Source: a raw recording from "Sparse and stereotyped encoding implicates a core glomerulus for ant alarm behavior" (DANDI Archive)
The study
The authors image the antennal lobe, the brain's first smell centre, in living clonal raider ants (Ooceraea biroi) given alarm pheromones, general odorants or paraffin oil (negative control). They ask how alarm pheromones are represented across glomeruli and how alike this is between individuals.

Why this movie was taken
It is one of many odour trials, from the unilateral alarm pheromone set; it was not picked for what it shows. A worker aged 91-98 days received the alarm pheromone 4-methyl-3-hexanol (12%) from 2.3 to 7.3 s. GCaMP6s in olfactory sensory neuron axons brightens as calcium rises. Right antennal lobe; up is lateral, right anterior, though the picture may be rotated or mirrored. Left panel: fluorescence, dim planes brightened, fixed contrast. Right panel: largest dF/F among the planes against the first two volumes, black 0% or less to white +325%; falls are not shown, and movement or depth drift can cause speckle, patches or bright edges. Each frame is a maximum projection of 8 of 33 planes (35-140 µm deep, 15 µm apart), so depth is lost. Sideways movement was corrected per plane; bleaching was not. 40 frames, about 1.2 s apart, 0-47.18 s; 0.385 µm per pixel.

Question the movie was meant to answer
Does fluorescence in the antennal lobe change around the odour, and if so where, when and for how long?

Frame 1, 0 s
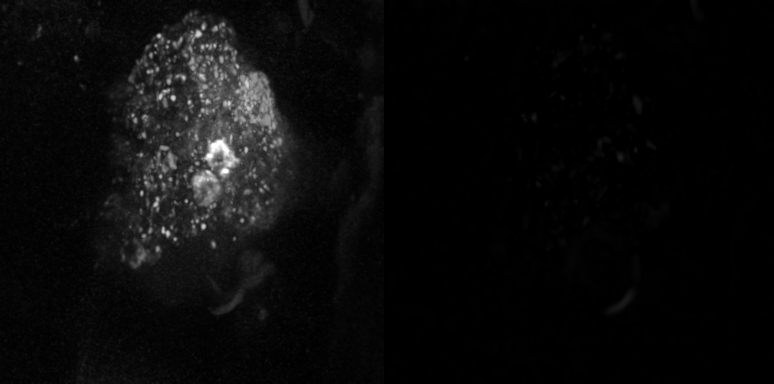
The antennal lobe is waiting at rest, about 2.3 s before the pheromone arrives. Olfactory sensory neurons in the antenna send their axons here. In insects generally, neurons sharing an odorant receptor converge on one glomerulus, where they contact local interneurons and projection neurons. Odour binding depolarises the sensory neurons, and spikes reaching their terminals open calcium channels, so the identity of an odour becomes a pattern of active glomeruli. Ants have hundreds of them. GCaMP6s sits in the sensory axons, so this movie reports the input to the lobe, not its output. The trial asks which terminals 4-methyl-3-hexanol recruits, and for how long.

The axons already outline the lobe by their resting fluorescence. One glomerulus in the lower middle is brightest, with its labelled axons forming a rim around a dim core, as expected if terminals crowd the glomerular cortex; a rounder one adjoins it, and a larger granular territory lies at the lobe's edge. The scattered puncta are probably axonal varicosities or autofluorescent granules in this old worker. Resting brightness mixes indicator level with calcium, so it does not mark activity. The nearly black dF/F map shows no rise, as it must, since this volume helps define the baseline.

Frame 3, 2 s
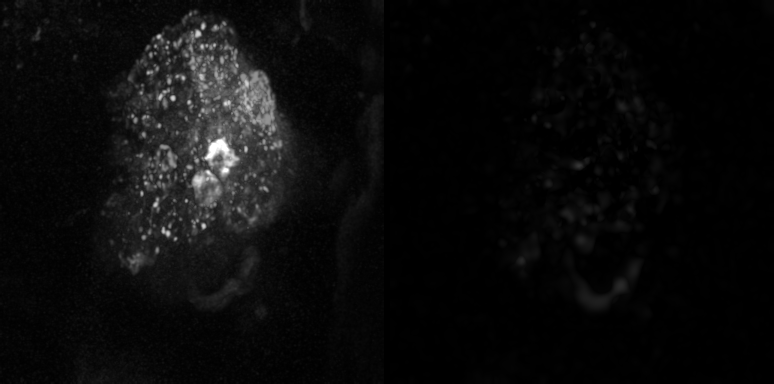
The sensory axons show no convincing odour response yet: the valve opens at about 2.3 s, within roughly the time of this volume, and vapour must still reach the antenna and its receptors. What changes looks mechanical. The brain has probably shifted slightly in depth, carried by muscle contraction or haemolymph pulsation in the living ant.

The evidence is that different parts of the same structures come into view. The rounder glomerulus gains a crisper outline, some puncta near the lobe's lower edge vanish while others appear, and a curved band outside the labelled neuropil changes shape, possibly trachea or another non-neural tissue. That band gives some of the strongest dF/F, below about 40%, whereas the lobe shows only scattered speckle. Calcium entry would be expected to brighten whole glomeruli in place. The bright-rimmed glomerulus and its round neighbour instead dim a little at 1 s and return to their 0 s brightness, so these wobbles follow the movement and set the size of change that cannot be read as sensory input.

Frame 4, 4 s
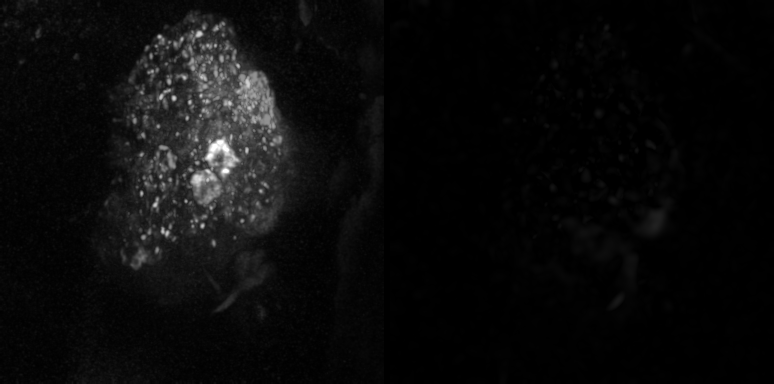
The sensory axons still give no clear response, though the valve has now been open for about 1.3 s. Transduction in insect olfactory neurons usually takes tens of milliseconds and GCaMP6s rises within several hundred, so either little vapour has reached the antenna, or these neurons respond weakly or not at all so far.

One place is worth following: a soft, glomerulus-sized patch at the lobe's lower edge has gained fluorescence, a few tens of percent. It could be terminals beginning to admit calcium. But the band just outside the lobe has changed from a curve into thin branching strands, and it also shows in the dF/F map, so tissue is still moving through the imaged depths and may have carried this patch into view. A real response should persist in place and grow.

The bright-rimmed glomerulus and its round neighbour show no matching dF/F rise, as expected if the odour has not yet reached their receptors.

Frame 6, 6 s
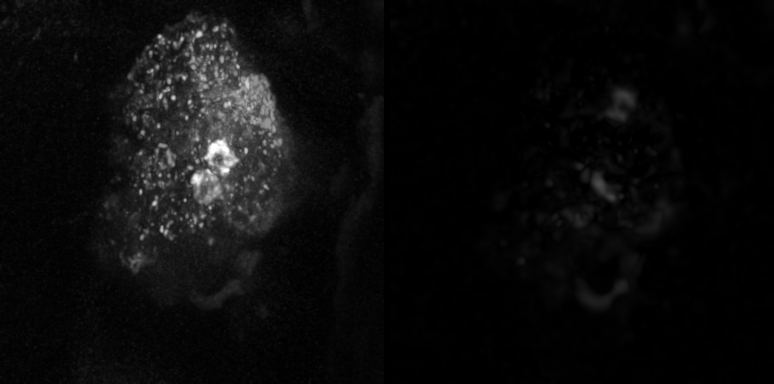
The sensory axons are probably starting to respond, about 3.7 s into the pheromone, but the brain has moved again at the same moment, so input and motion are hard to separate. Two compact dF/F patches, each peaking somewhere near 75-95%, appear after a quiet 5 s volume: one in the upper lobe beside the granular territory, and a crescent between the bright-rimmed glomerulus and its round neighbour. The upper patch could be calcium entering terminals, because it is roughly glomerulus-sized and sits where the axons look diffusely brighter.

The crescent is at least as strong. Its round glomerulus has brightened by about a tenth, and a crescent of the same shape lights up in this place in another trial of the same odour in this ant, so it is a fair candidate for a second input despite the shift. The band outside the lobe has returned to a curve, giving an arc in the map that cannot be sensory input if the band is non-neural.

The patch at the lobe's lower edge faded by 5 s and is only weakly present now, so it was probably carried into view rather than activated.

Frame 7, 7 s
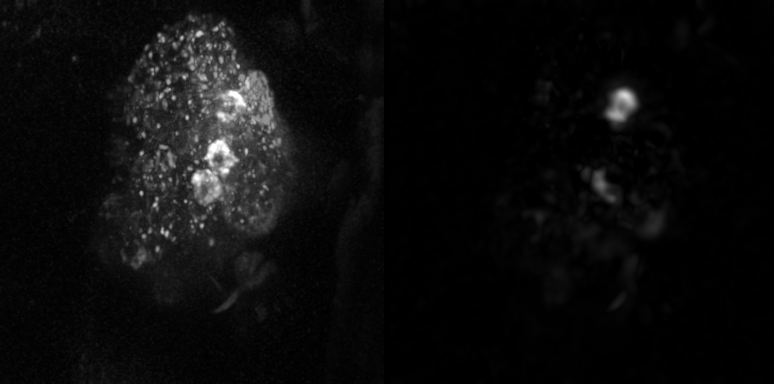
Sensory axons in one glomerulus are now clearly admitting calcium, near the end of the pheromone pulse. The upper patch seen at 6 s has grown in place, from under 100% to a peak of about 275% dF/F, and a bright-rimmed glomerulus now stands out beside the granular territory where the axons were only diffuse. Its rise is a ring around a dimmer core, which fits terminals crowded in the glomerular cortex.

Movement is a poor explanation, because the band outside the lobe has swung back to thin strands while this signal kept climbing. The crescent by the round neighbour also grows, to a peak of about 130%, through the same swing, which supports a second, weaker input. A faint patch at the lobe's lower edge remains ambiguous.

Most of the lobe stays quiet, so recruitment is sparse. The delay of several seconds probably reflects vapour delivery rather than slow transduction: other odours and other ants on this rig also respond only 3-6 s after the valve, and in a similar experiment from the same laboratory the first five volumes served as baseline because responses typically came later (PMC11265976).

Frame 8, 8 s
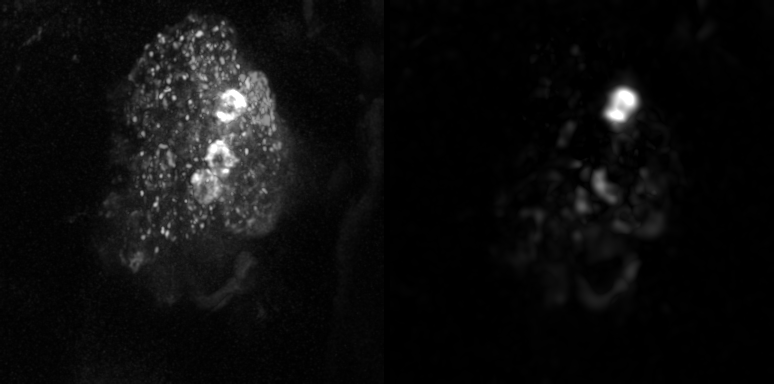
The sensory axons in the upper glomerulus are still accumulating calcium about a second after the valve closed. Their dF/F now reaches the top of the scale (+325%) in two lobes around a dimmer core, and the axons form an almost complete bright ring, rivalling the glomerulus that was brightest at rest. The response began several seconds after the valve opened, so the vapour probably also leaves the antenna late; the receptors may simply still be inside the delayed pulse. GCaMP6s, slow to rise and slower to decay, would stretch out even a drive that has ended.

The band outside the lobe has returned to its curve, so the brain moved again. The upper signal has climbed through both positions, which makes movement a still poorer explanation. The crescent at the round neighbour has climbed too, to a peak of about 165%, supporting a second input there. New faint patches appear with the shift: one on that neighbour's opposite side, a small one in the inner lobe, and a cluster toward the edge of the lobe. They are not yet evidence of wider recruitment.

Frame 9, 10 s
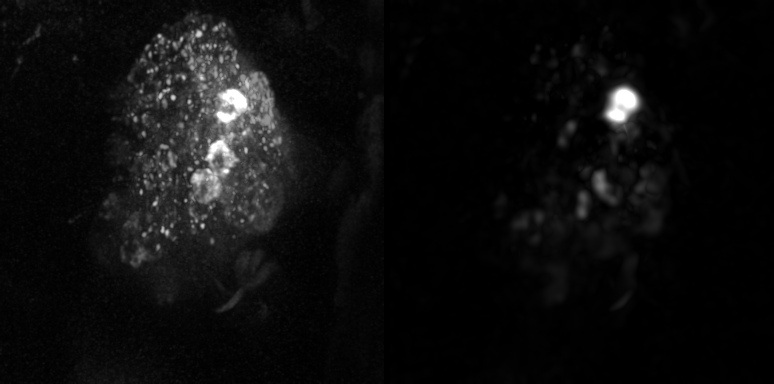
The sensory axons of the upper glomerulus are still gaining calcium about 2.4 s after the valve closed. The part of their dF/F at the top of the scale has nearly doubled in area and the dimmer core is filling in, although clipping hides the true peak and light spreading from the bright rim could account for some of the filling. Since the response started 3-4 s after the valve opened, a pulse delayed by the same amount would still be reaching the antenna now, so continued growth need not mean that vapour lingers abnormally.

The band outside the lobe has returned to thin strands, so the brain moved again, which helps sort the weaker signals. The crescent on the round neighbour persists almost unchanged, and so does the patch on its opposite side. Together they may be the terminal-rich rim of one more weakly driven glomerulus. The small patch in the inner lobe has strengthened to a peak near 90%, and the cluster toward the lobe's edge holds, so these may be further weak inputs; both places also brighten in another trial of this odour in this ant. Faint patches towards the lobe's lower edge changed shape with the shift, so they remain probable movement.

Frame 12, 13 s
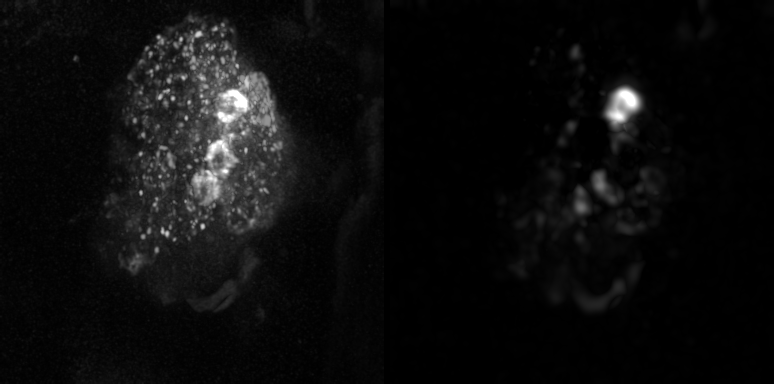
The sensory axons of the upper glomerulus have passed their peak and are starting to clear calcium, about 6 s after the valve closed. The dF/F area at the top of the scale was largest at 10 s, is a third smaller at 11 s, and shrinks further at 12 and 13 s. A dimmer core reappears inside the rim, and the axon ring itself is less intense. A start of decline 5-6 s after the first rise fits a 5 s pulse that arrived late. The decline is gradual, and most of the signal remains; slow GCaMP6s decay, slow removal of calcium from strongly driven terminals and leftover vapour could all contribute. Clipping hides how far the peak has dropped.

The brain keeps rocking between two positions: the band outside the lobe alternates between strands and a curve, and its broad arc now shows in the dF/F map. The crescent on the round neighbour persists through every swing, peaks near 200% at 12 s and falls back at 13 s, and the patch opposite persists too, supporting a weaker second input. The small inner-lobe patch and the cluster toward the lobe's edge also outlast the swings, fading slightly, as weak inputs would. Faint patches lower in the lobe still change with the motion.

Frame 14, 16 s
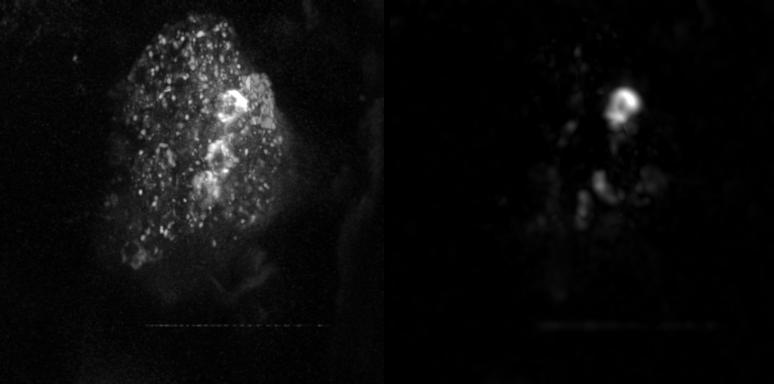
The sensory axons of the upper glomerulus keep clearing calcium, about 8.4 s after the valve closed, but slowly. The response falls by somewhat under a tenth in each volume, and by 16 s its dF/F shows a clear dim core inside a ring, with the top of the scale reached only on the side facing the granular territory. That side may hold more terminals, or simply lie better within the imaged planes. A fall this shallow is slower than GCaMP6s usually clears, so either thinning vapour still drives these receptors or the terminals themselves remove calcium slowly.

The glomerulus that was brightest at rest has begun to dim, by about a tenth since 12 s, while the granular territory has not. Reduced input, presynaptic inhibition or faster bleaching could each do this.

The band outside the lobe has gone from curve to strands, and its dF/F arc and most faint patches low in the lobe vanished with it, confirming those as movement. The crescent on the round neighbour survives, only slightly dimmer, and the small inner-lobe patch is still there, fading slowly. The patch opposite has stretched and dimmed, so its shape at least is affected by movement, and the reading of the two as one glomerulus's rim stays tentative.

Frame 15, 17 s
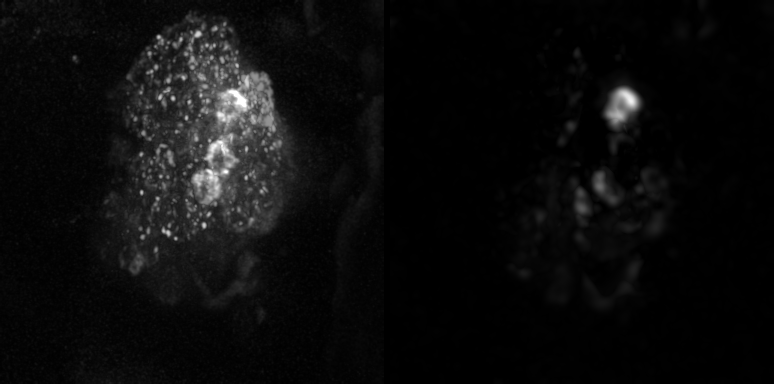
The sensory axons of the upper glomerulus are still clearing calcium slowly, about 9.6 s after the valve closed. Their dF/F ring is dimmer all round than at 16 s, with only the side facing the granular territory still near the top of the scale. The axon rim also looks less complete, but the brain moved again in this interval, so part of this one-step drop may be terminals leaving the imaged depths. The fall since about 12 s spans both brain positions, so the slow decline itself is probably real.

The band outside the lobe is back to its curve, and its V-shaped dF/F trace has returned along with faint patches around the lower lobe, as expected of movement. The crescent on the round neighbour is essentially unchanged, and the patch opposite has become more compact and somewhat brighter. A weaker second input remains likely, and it has fallen proportionally less than the upper one over the same volume.

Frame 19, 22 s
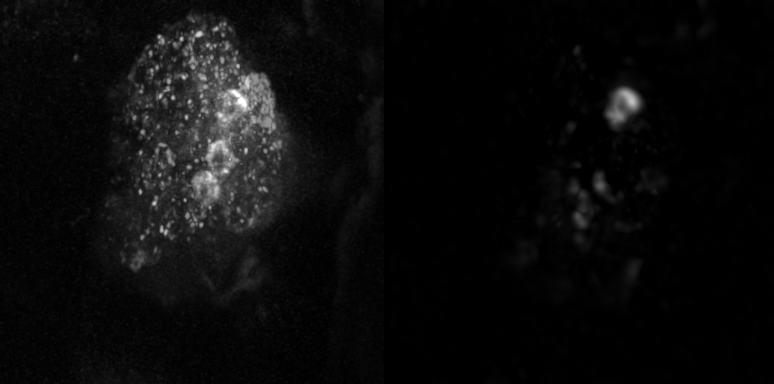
The sensory axons of both responding glomeruli keep clearing calcium, about 14.5 s after the valve closed. In the upper glomerulus the decline is slow: its dF/F ring dims only slightly through 21 s, then more visibly at 22 s, and the side facing the granular territory stays strongest throughout. So long a tail outlasts normal GCaMP6s decay. The terminals may still be receiving drive, from pheromone clinging to the tubing or antenna or from neurons that keep firing, or they may extrude a large calcium load slowly; in fly sensory terminals calcium need not follow firing (PMC6581506). This movie cannot separate these.

The crescent on the round neighbour narrows and dims, mostly after 18 s, while the band outside the lobe keeps shifting, which favours a real decay of the weaker input. The patch opposite splits and re-forms between volumes with only a shallow decline, so it is less convincing as part of the same glomerulus's response. The small inner-lobe patch fades steadily. No new glomerulus has been recruited.

The glomerulus brightest at rest has now lost about a quarter of its resting brightness while the granular territory is almost unchanged, so uniform bleaching does not explain it.

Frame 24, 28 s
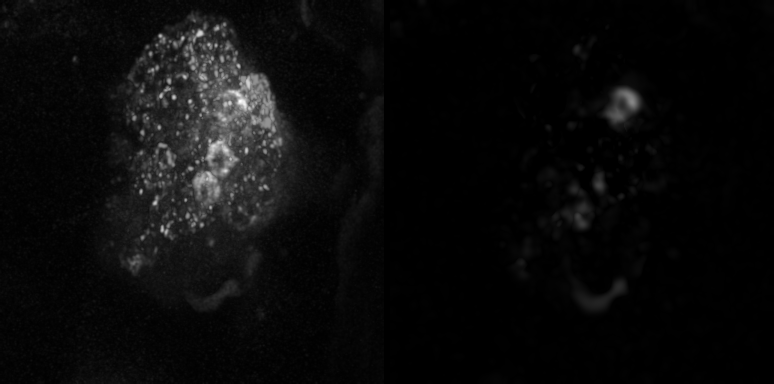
The sensory axons of the upper glomerulus are still slowly clearing calcium about 20.5 s after the valve closed, and remain well above baseline. Their dF/F ring recovers slightly at 23 s, then fades through 28 s to a peak of about 170%, staying strongest on the side facing the granular territory. The fall at 27 s from 23 and 24 s is far larger than the volume-to-volume wobble that movement causes, so it is not just movement. The signal is now well under half its plateau. Residual pheromone, continued firing or slow removal of calcium from the terminals remains more likely than indicator decay alone.

The crescent on the round neighbour re-brightens at 23 and 24 s, dims at 25 s, partly recovers at 27 s and dims again. Beneath these swings it keeps declining, to about a third of its earlier level, so the weaker input is fading as well. The patch opposite tends to strengthen when the band outside the lobe curves, which suggests that the brain's rocking brings different parts of this region into the imaged planes and blurs the exact time course.

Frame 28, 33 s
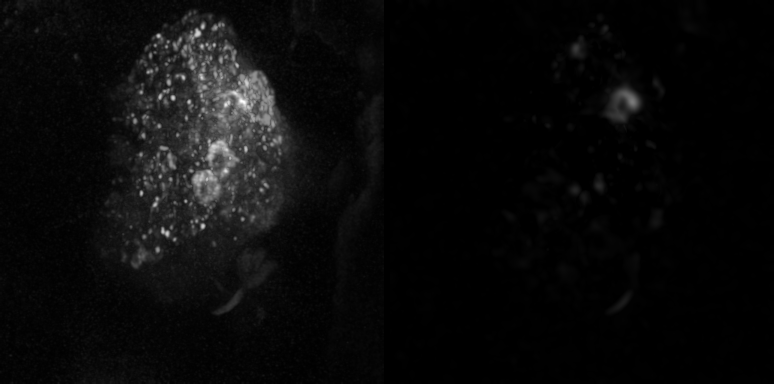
The sensory axons of the upper glomerulus are still slowly clearing calcium, about 25 s after the valve closed. Their dF/F ring fades only a little, to a peak of about 150%, keeping a dim core and its strongest side facing the granular territory. It stays in place and dips only slightly when the band outside the lobe curves, so the sustained signal is not a product of movement, though movement adds to its small swings. Residual pheromone, continued firing or slow calcium clearance probably sustains it.

The crescent on the round neighbour is now only a small, faint spot. It is weaker at 30 and 33 s than at 27 s in comparable brain positions, so a real decline of this weaker input is likely. The patch opposite is obvious at 28 and 29 s with the curve, but nearly vanishes with strands at 30 and 33 s, so what remains of it is mostly movement. A faint spot near the lobe's upper tip brightens at 33 s, but it has come and gone at similar strength since about 8 s, so it is not new recruitment.

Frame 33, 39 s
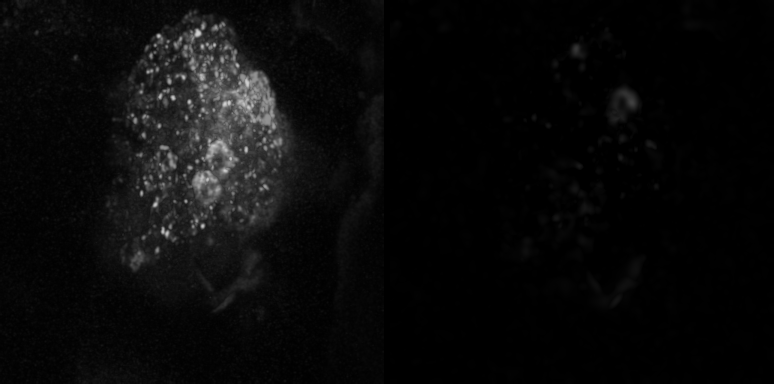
The sensory axons of the upper glomerulus are still clearing calcium about 31 s after the valve closed, and some remains. Their dF/F ring dims at 35 s, partly recovers at 36 s, then falls through 38 and 39 s to a peak of about 80%, still strongest on the side facing the granular territory. The axon rim no longer stands out from the surrounding neuropil. Weakening drive, as residual pheromone disperses or after-firing subsides, or slow emptying of the terminals, would explain the overall decline.

The last drop is probably exaggerated by movement: the band outside the lobe takes a fainter V shape, and speckle spreads below the ring, as if the brain had settled at a slightly different depth.

The crescent on the round neighbour brightens slightly at 34 s, then becomes nearly indistinguishable from speckle, so the second input has probably ended or left the imaged depths. The spot near the lobe's upper tip waxes and wanes without growing, which argues against late recruitment.

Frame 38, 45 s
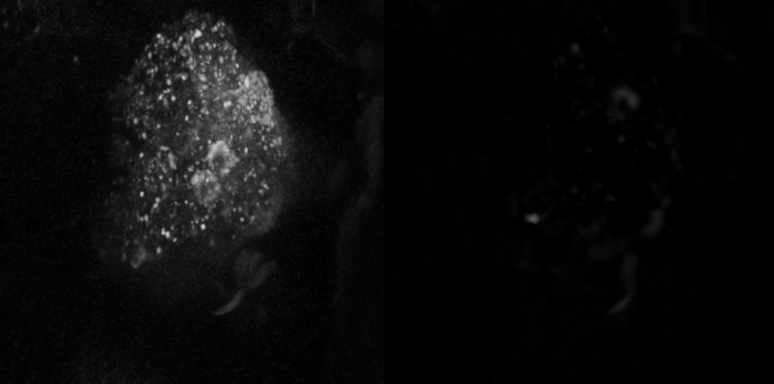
The sensory axons of the upper glomerulus have cleared most of their calcium, but a small excess probably persists about 38 s after the valve closed. Their dF/F ring fades unevenly: it is a partial ring peaking near 70% through 42 s, drops sharply to about 40% at 44 s, then partly returns at 45 s, still stronger on the side facing the granular territory. The rebound means the 44 s drop was at least partly movement, so the end of the response cannot be timed exactly. Weakening drive from residual pheromone or after-firing, or slow calcium clearance, remains the likely cause of the overall fall.

The patch at the round neighbour's far side returns at 40 and 42 s, when the band outside the lobe curves, and weakens with strands, further supporting movement. By 45 s the band is back in the strand form it had at 33 s, so the brain has returned to a familiar position rather than reached a new depth. An arc along the lobe's edge appears with that swing, as its lower-edge patch has before, and is probably tissue carried into view. A small bright spot low in the lobe is different: a punctum appears there within one volume while its neighbours hardly change. It is far smaller than a glomerulus, so it is not new recruitment.

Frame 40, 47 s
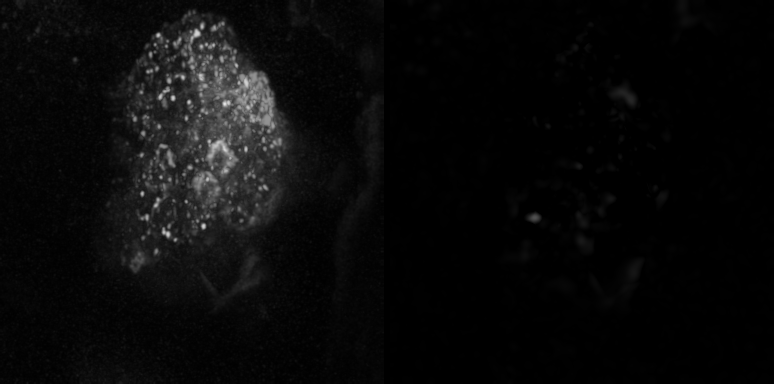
The sensory axons of the upper glomerulus end the recording with a small calcium excess probably still present, about 40 s after the valve closed. Their dF/F has shrunk from a partial ring to a faint arc of roughly 50% at its brightest, mainly on the side facing the granular territory, and changes little from 46 to 47 s. Slow drift in depth or an unsettled baseline could account for part of this residue, so full recovery cannot be timed.

The band outside the lobe has become a V and the arc along the lobe's edge fades with it, which supports movement. The small bright spot low in the lobe persists through that change, so it is not tied to one brain position. It is much smaller than a glomerulus, and is probably a punctum that shifted into the planes.

The glomerulus brightest at rest ends about 40% dimmer than it began, and its round neighbour about 30% dimmer, against 5-10% for the granular territory and puncta.

Overall, one glomerulus received strong input, detectable from about 6 s, highest around 8-11 s and fading over tens of seconds. The crescent marks a weaker second input, probable because it recurs in another trial of this odour in this ant. Without the paraffin oil trial, this movie alone cannot separate pheromone from airflow.

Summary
Olfactory sensory neurons carry odour signals from the antenna to the antennal lobe. In insects generally, neurons sharing a receptor converge on one glomerulus. GCaMP6s in their axons reports calcium entering at this input stage, not the lobe's output.

The lobe showed no clear response until about 6 s, 3.7 s after the valve opened; other odours and ants on this rig are similarly late, so delivery is the likely cause. Terminals in one upper glomerulus, beside the granular territory, then admitted calcium strongly. By 7 s their signal formed a ring, and around 8-11 s it was broadly clipped at the top of the dF/F scale, most widely at 10 s. It then declined slowly, halving about every 12 s, to a peak near 170% at 28 s and a remnant near 50% at 47 s. GCaMP6s decay alone should be faster.

A crescent on a lower, round glomerulus rose from 6 s to nearly 200% at 12 s and faded by about 30 s. It is probably a weaker second input, since it recurs in another trial of this odour in this ant. A small inner-lobe patch and a cluster toward the lobe's edge, from 8 s to about 25 s, may be still weaker inputs. The brain rocked in depth throughout, blurring the weak signals. Most of the lobe showed no convincing rise.

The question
Mostly answered. Fluorescence clearly rises in one upper glomerulus: absent at 0 s, strong at 7 s, clipped around 8-11 s and still in places at 16 s, ring-shaped at 28 s, nearly gone at 47 s. The rise stayed in place through repeated brain movements, so it is very probably real calcium entry. Its end cannot be timed exactly, because late drops and rebounds followed depth shifts, and clipping hides the peak. The second, weaker response (7 and 16 s) is probable. A 4-methyl-3-heptanol trial in the same ant shows no comparable ring, which argues against airflow alone, but that brain moved more. Without a paraffin oil trial, airflow or solvent is not excluded, and the dF/F map hides decreases.

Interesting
1. The upper glomerulus's input outlasted the valve pulse by tens of seconds. This could mean persistent receptor firing, useful for sustained alarm, slow removal of calcium from the terminals, or merely clinging vapour. The long tail is nearly certain, its cause unknown. In flies, some sensory axon responses are prolonged even with steep odour offsets (PMC5960692). A photoionisation detector at the antenna, with antennal recordings, would separate the explanations.

2. Its response formed a ring around a dim core, strongest toward the granular territory late in the decline. Terminals probably crowd the glomerular cortex, perhaps unevenly. I am fairly sure of the ring, less of the asymmetry: in the other trial of this odour the opposite lobe of the ring was the stronger, so depth sampling may produce it. Finely spaced stacks with synaptic staining would test it.

3. The glomerulus brightest at rest held steady to 12 s, then lost about 40% of its brightness by 47 s, while the granular territory and puncta lost only 5-10%. Uniform bleaching cannot explain this. Odour-evoked inhibition of its neurons (known in flies, PMC5676773) or presynaptic inhibition could, but so could faster bleaching at its depth or drift, and it also dims in the other trial; my confidence is low. Signed dF/F from drift-corrected volumes, compared with oil trials, would show whether the fall follows odour; blocking GABA receptors would test presynaptic inhibition.

